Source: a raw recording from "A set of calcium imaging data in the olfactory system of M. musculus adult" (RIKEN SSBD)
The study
In vivo two-photon GCaMP imaging at several levels of the adult mouse olfactory system, comparing activity during nasal airflow (natural breathing, artificial sniffing or continuous flow) and during odors at several dilutions.

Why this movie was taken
It is one trial of a series with benzaldehyde or valeraldehyde under periodic or continuous airflow; at least one other trial has the same caption. Here: olfactory bulb mitral/tufted cells (dendrites in glomeruli, inferred), GCaMP variant not recorded, valeraldehyde 1:100 and periodic airflow, one artificial sniff per 0.6 s (all inferred from labels, the sniff rate also from signals). Stimulus times are not recorded; odor onset at about 54 s is inferred from sampled trials of the series. Both panels show the same 509 x 24 µm strip (0.66 µm per pixel, enlarged 3x). Top: gray fluorescence, fixed contrast, lightly smoothed. Bottom: dF/F against the mean of 47-52 s, 4 µm blur: black no change, red +30%, yellow +80%, white +150% or more, blue -25%, cyan -50%. 207 frames, 0.106 s apart, each the mean of 3 scans (about 5-6 frames per sniff), 47.0-68.8 s of a 76 s recording. No motion or bleaching correction; detector offset not subtracted. No printed clock.

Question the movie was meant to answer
Does calcium signal change with the sniff cycle and around the inferred odor time, and if so where along the strip, when and in which direction?

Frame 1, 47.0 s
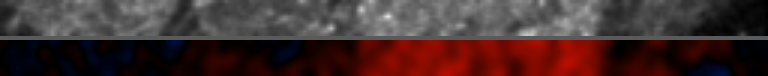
Mitral and tufted cells are the bulb's output neurons, and each usually sends one apical dendrite into a single glomerulus. There it receives glutamate from olfactory sensory neurons that share one receptor type, while local interneurons inhibit both the sensory terminals and the dendrites. The strip probably crosses four or five neighbouring glomeruli, seen as finely mottled neuropil separated by darker gaps. GCaMP reports calcium entering these dendrites through synaptic receptors and voltage-gated channels as they depolarise.

Air alone can drive the pathway: in other work, nasal airflow entrains the bulb, presumably because sensory neurons are mechanosensitive [PMC5906445], so some glomeruli follow each sniff. The trial asks how this rhythm, here one artificial sniff per 0.6 s, combines with valeraldehyde expected at about 54 s.

Before odor, one broad territory right of centre already holds calcium roughly 15-20% above its own 47-52 s mean. It is about 160 µm long, twice the typical effective glomerular diameter of 78 µm [PMC12686850], so possibly two glomeruli. Its neighbours stay close to their means, and the step falls sharply at its borders, as expected if input is sorted by glomerulus. Because that mean averages over sniffs, these dendrites are probably near the peak of an airflow response. One frame cannot separate this from spontaneous activity; repetition every 0.6 s would.

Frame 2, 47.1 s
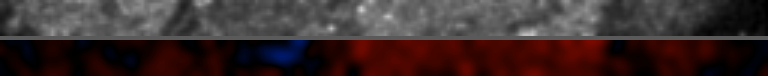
The dendrites in the active territory are already losing calcium, as expected if excitation from an air-driven sniff is ending. Within 0.1 s their signal drops from roughly 16% to about 9% above the pre-odor mean. It falls across the whole territory while the borders stay in place, so the dendrites are probably losing a shared glomerular input rather than switching off one by one. The right neighbour and the far-left neuropil do not dim with it, which argues against the tissue simply moving out of focus.

Underneath, sensory terminals are probably releasing less glutamate, perhaps helped by local inhibition, while pumps and exchangers clear calcium from the dendrites. GCaMP releases calcium slowly, so the electrical response may have ended sooner than this signal suggests.

The centre of the left neighbour dips by about 4%, to just below its mean. This is small, and that mean would include any peaks of its own, so it is not evidence of inhibition. The main territory's fall fits a sniff rhythm, but a repeat is still needed.

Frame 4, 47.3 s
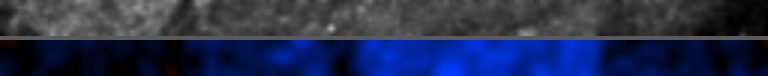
The active territory's mitral and tufted dendrites keep clearing calcium and reach the low side of their cycle. Their signal goes from about 9% above the pre-odor mean to 5% below it within 0.1 s, then to about 17% below after another 0.1 s. This is probably not inhibition below rest: the mean includes sniff peaks, so dendrites between sniffs should fall under it. Excitation has probably paused while pumps and exchangers remove calcium, with any help from inhibitory interneurons unseen.

The drop stays confined by the same sharp right-hand border. A small bright structure at the territory's left edge fades with it, while another just outside stays bright, favouring calcium loss over a focus shift. Both neighbours now dip as well, by only about 5-10%. They may share a weaker rhythm, receive out-of-focus light from the active territory, or reflect slight tissue movement.

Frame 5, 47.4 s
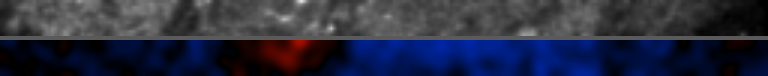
A second group of dendrites is now switching on while the main territory is still in its trough. In the neighbour just to its left, a patch about 50 µm wide goes from about 9% below its pre-odor mean to roughly 13% above it within 0.1 s, and to 20% in places. Small bright structures inside, probably dendrites or a tufted cell body, gain most. Tissue movement is unlikely, because the surrounding neuropil keeps its pattern and does not brighten with it.

Such a compact patch could be one small glomerulus, or the edge of one, receiving its own sensory input at a different sniff phase. A spontaneous burst of tufted cells is equally possible; only repetition every 0.6 s would favour the sniff. Either way, light scattered from the main territory cannot explain this neighbour's rise.

The main territory recovers slightly, from about 17% to 11% below its mean, so its calcium loss has stopped; whether new excitation has begun there is unclear.

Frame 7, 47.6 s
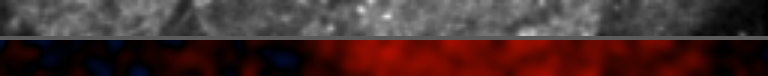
The main territory's mitral and tufted dendrites have been excited again, about 0.6 s after the first high signal. This first repeat strongly favours an airflow-driven sniff response over spontaneous activity. Their calcium jumps from about 11% below to 14% above the pre-odor mean within 0.1 s, then holds. The rise across the whole territory is faster than the earlier fall, as expected if sensory terminals release glutamate together and calcium and GCaMP then recover more slowly. The small bright structures at its left edge brighten too, probably dendrites or cell bodies of the same group.

The left-hand patch, which rose first, is also first to fade: it is back near its mean while the main territory still holds its peak. Its dendrites may follow an earlier sniff phase, perhaps cut short by inhibition, or have fired one spontaneous burst; activity near 48.0 s would favour the sniff.

The right-hand neighbour reaches about 10% above its mean only after the main territory has risen. That lag hints at its own weak, later input rather than scattered light alone.

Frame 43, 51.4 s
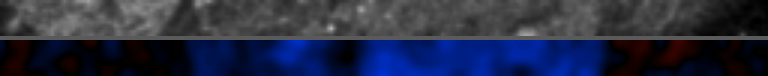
The air-driven rhythm is stable before odor, and it reaches neighbouring glomeruli at different sniff phases. In the cycle ending here, the left neighbour's dendrites rise first, to about 12% above the pre-odor mean and above 20% in places. The main territory follows about 0.1 s later, reaching about 15%, and the right neighbour gains only about 5% after another 0.1 s. Now the first two are about 10-15% below their means while the right neighbour is still slightly above, so scattered light cannot explain its rhythm.

The left-hand burst returns at the phase seen at 47.4 s, six sniffs later, which makes a spontaneous burst unlikely. That patch now looks like the strongest part of a whole glomerulus about 90 µm wide, because the full width dips together.

The stagger probably reflects differences in receptor sensitivity to airflow, or in local inhibition. The far-left neuropil swings only about 3% around its mean, peaking roughly 0.1 s after the main territory. Air therefore drives it weakly at most, and out-of-focus light may contribute. Peaks and troughs match those near 47 s, showing no clear adaptation.

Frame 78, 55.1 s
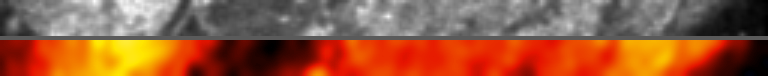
Valeraldehyde has probably reached the sensory neurons, recruiting glomeruli that air barely drove. At 54.5 s the right neighbour and far-left neuropil are modestly raised while the main territory is still in its trough. Within 0.2-0.3 s the main dendrites rise to about 120% above their pre-odor mean and the right neighbour to about 150% or more. The right neighbour now leads, reversing its lag in air, so odor input probably arrives on its own timing.

By 55.1 s, at the sniff phase of the earlier trough, the main dendrites retain 30-40% and the right neighbour about 50-60%. The far left's strongest part holds near 75% without falling, suggesting sustained input or slow calcium clearance. A thin process in the dark gap also brightens, probably a dendrite.

The left neighbour's core rises by no more than about 15% above its mean, similar to its burst in air. Its edge gains may include light from bright neighbours; odor insensitivity or lateral inhibition could explain its weak response. Fixed borders and unequal gains argue against movement.

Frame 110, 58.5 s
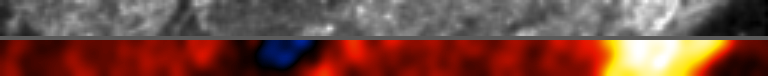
The glomeruli now handle the continuing odor differently, a few seconds after its probable arrival. The right neighbour's dendrites keep a strong sniff-locked response, cycling from about 55-60% to at least 150% above the pre-odor mean, so odor input probably continues. The main territory's peak fell from about 120% to 85% and 55% over the first three odor sniffs, then settled near 45%. Its trough is again below the mean, by about 10%, though not as deep as in air. Both rise together, so the right neighbour's earlier lead is no longer resolvable.

The far-left dendrites have declined steadily from about 65-75% to 15-20% with little rhythm, which weakens the idea of sustained input there. Sensory adaptation or growing presynaptic inhibition could explain both declines; a uniform fall in odor fits less well. In other work, glutamate input to these dendrites often adapts over successive sniffs [PMC8059884].

The left neighbour still bursts slightly ahead of the main territory, but its core now reaches only about 5% above its mean, and its brightest structures swing about 60% as far as in air. Lateral inhibition is plausible, although reduced sensory input would look the same; bleaching is unlikely, since its neighbours remain raised on average.

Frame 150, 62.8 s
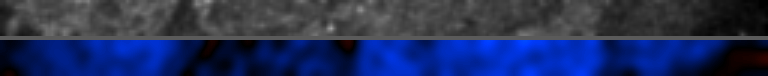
Valeraldehyde drive has probably ended, leaving the glomeruli it excited below their pre-odor activity. The right neighbour's last large response, the tenth odor sniff, peaked near 60.2 s; its calcium then fell below its mean by about 61.0 s and is now 10-15% under it with little rhythm. The far-left dendrites crossed their mean near 60.9 s and have sunk to about 15% below it. Because air barely drove the far left before odor, its deficit is more than a sniff trough. The main territory still follows air, but over a lower, smaller range, from about 26% to 10% below its mean.

The left neighbour, whose burst was reduced during odor, regains full bursts from about 61.2 s, now about 14% above its mean and roughly 0.1 s before the main territory peaks. This shows that airflow continues and fits release from lateral inhibition.

Selective loss in odor-driven glomeruli, with this burst intact, argues against uniform bleaching or defocus. Adapted sensory neurons, lingering presynaptic inhibition or hyperpolarised mitral and tufted cells could each explain it. In other work, suppressed calcium in these dendrites during odor is nearly always matched by suppressed glutamate input [PMC8059884]; whether that holds after odor is not shown here.

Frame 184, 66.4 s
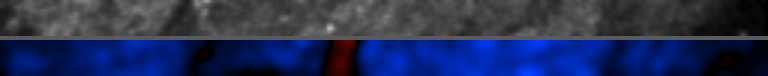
The glomeruli are recovering from the odor period at different rates, so lingering suppression is now more specific. The main territory's dendrites still fall about 25% below their pre-odor mean between sniffs, but air now lifts them to about 5% below it, compared with 10% below earlier. The right neighbour regains a weak, late rhythm, from about 15% to 5% below its mean. The far-left dendrites stay near 15% below, so their deficit has lasted several seconds, but a small late rhythm of about 3% either way is re-emerging there, similar to the one before odor.

The left neighbour bursts to about 15% above its mean, and above 20% in places, at least matching its pre-odor response and again peaking just before the main territory. Slowly fading presynaptic inhibition or sensory adaptation in the recruited glomeruli would fit this unevenness.

A boundary band about 20 µm wide between the left neighbour and the main territory peaks later than both, roughly 10% above its mean and 15-20% at its brightest, and remains raised as the main territory falls. Light spreading from its two earlier neighbours cannot give that late phase, so the band probably contains a separate small glomerulus or dendrites. The bright structures just inside the main territory still peak with it.

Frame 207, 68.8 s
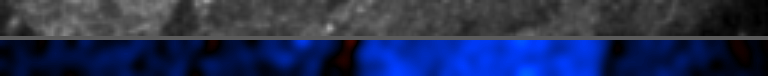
The odor-recruited glomeruli are returning toward their pre-odor state, and the lingering deficit now lies mainly in the main territory. The far-left and right-neighbour dendrites are mostly within 5-10% of their means, so the far left's deficit was slow but reversible. That fits fading presynaptic inhibition or sensory adaptation, and argues further against bleaching.

Air still drives a staggered sequence. The left neighbour bursts to 10-15% above its mean, the main territory peaks about 0.1 s later, and the boundary band reaches about 10-14%, near 20% at its brightest, roughly 0.1 s after that. The band's late peak recurs on successive sniffs while the main dendrites lose calcium, strengthening the case for a separate small glomerulus or dendrites.

The main dendrites reach only about their mean before dropping to 20-25% below it, whereas before odor they peaked near 15% above. Their drive probably remains weakened, although the left neighbour's intact burst argues that airflow itself is unchanged. The far left now cycles weakly, from about 11% to 2% below its mean with a late phase, much as before odor, though out-of-focus light may contribute.

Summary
Olfactory sensory neurons sharing one receptor type drive the mitral and tufted dendrites of one glomerulus, while interneurons set the gain. GCaMP reports the resulting calcium. From 47 to 54 s, air alone drove some glomeruli every 0.6 s: the left neighbour burst first, the main territory followed about 0.1 s later, the right neighbour lagged weakly, and the far left swung only about 3%.

Valeraldehyde probably arrived at about 54.5 s and drove ten sniffs, to about 60.5 s. The main territory rose to about 120% above its mean, the right neighbour to 150% or more and the far left to about 75%, while the left neighbour's core stayed within 15%. The main peak fell to 55% by the third odor sniff and about 45% by 58.5 s, and the far left faded to 15-20%, but the right neighbour still cycled strongly.

The far left fell through baseline near 60.9 s, then into a deficit deepest at about 64-65 s. By 68.8 s it had mostly recovered; the main territory remained low. Adaptation and inhibition could both contribute.

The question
Largely answered. Calcium clearly changes with the sniff cycle: the main territory swings from about 15% above to 17-20% below its mean (47.0, 47.3 and 47.6 s), and the left neighbour bursts slightly earlier (47.4 s). Under continuous airflow (a benzaldehyde trial) this rhythm is absent before odor, so pulsed air drives it. Around the inferred odor time, calcium rises in the far left, main territory and right neighbour (54.5-55.1 s), while the left neighbour's burst shrinks (58.5 s). Afterwards the recruited glomeruli fall below baseline (62.8 s) and recover unevenly (66.4 and 68.8 s). A second valeraldehyde trial repeats this pattern with odor onset near 54.9 s. The odor link is still inferred, since valve times and an odor-free control are missing. With 5-6 frames per sniff, single lags near 0.1 s are approximate, though they recur over many sniffs.

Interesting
1. The far-left deficit deepens for about 3-4 s after calcium crosses baseline (60.9 to 64-65 s), then fades. With benzaldehyde and periodic air, the far left reaches a similar peak but keeps no comparable lasting deficit, so strong excitation alone does not cause it. I am confident of the time course, not the cause. In other work, mitral/tufted suppression during odor persisted when GABA-B receptors were blocked [PMC8578712], so presynaptic inhibition is not the favoured explanation. Imaging glutamate input and sensory terminals would separate reduced sensory firing from inhibition within the bulb.

2. The left neighbour bursts to air, bursts only weakly during valeraldehyde and fully again from about 61.2 s. The second trial agrees. With benzaldehyde its core sinks to about 18% below its mean during odor and stays low for seconds afterwards, so the effect depends on the odor. Lateral inhibition from recruited glomeruli could do this, but so could odor acting on its receptors. Comparing its sensory input with its output, or silencing local interneurons, would test this.

3. A band about 20 µm wide beside the main territory peaks roughly 0.1 s after it on successive late sniffs (66.4 and 68.8 s), later than both flanks. In the continuous-airflow benzaldehyde trial, a thin oblique process at about this place stays excited while both flanks sit near or below their means. This favours a separate dendrite or small bundle, though a small glomerulus remains possible. Confidence is moderate; faster imaging and a z-stack would show which.

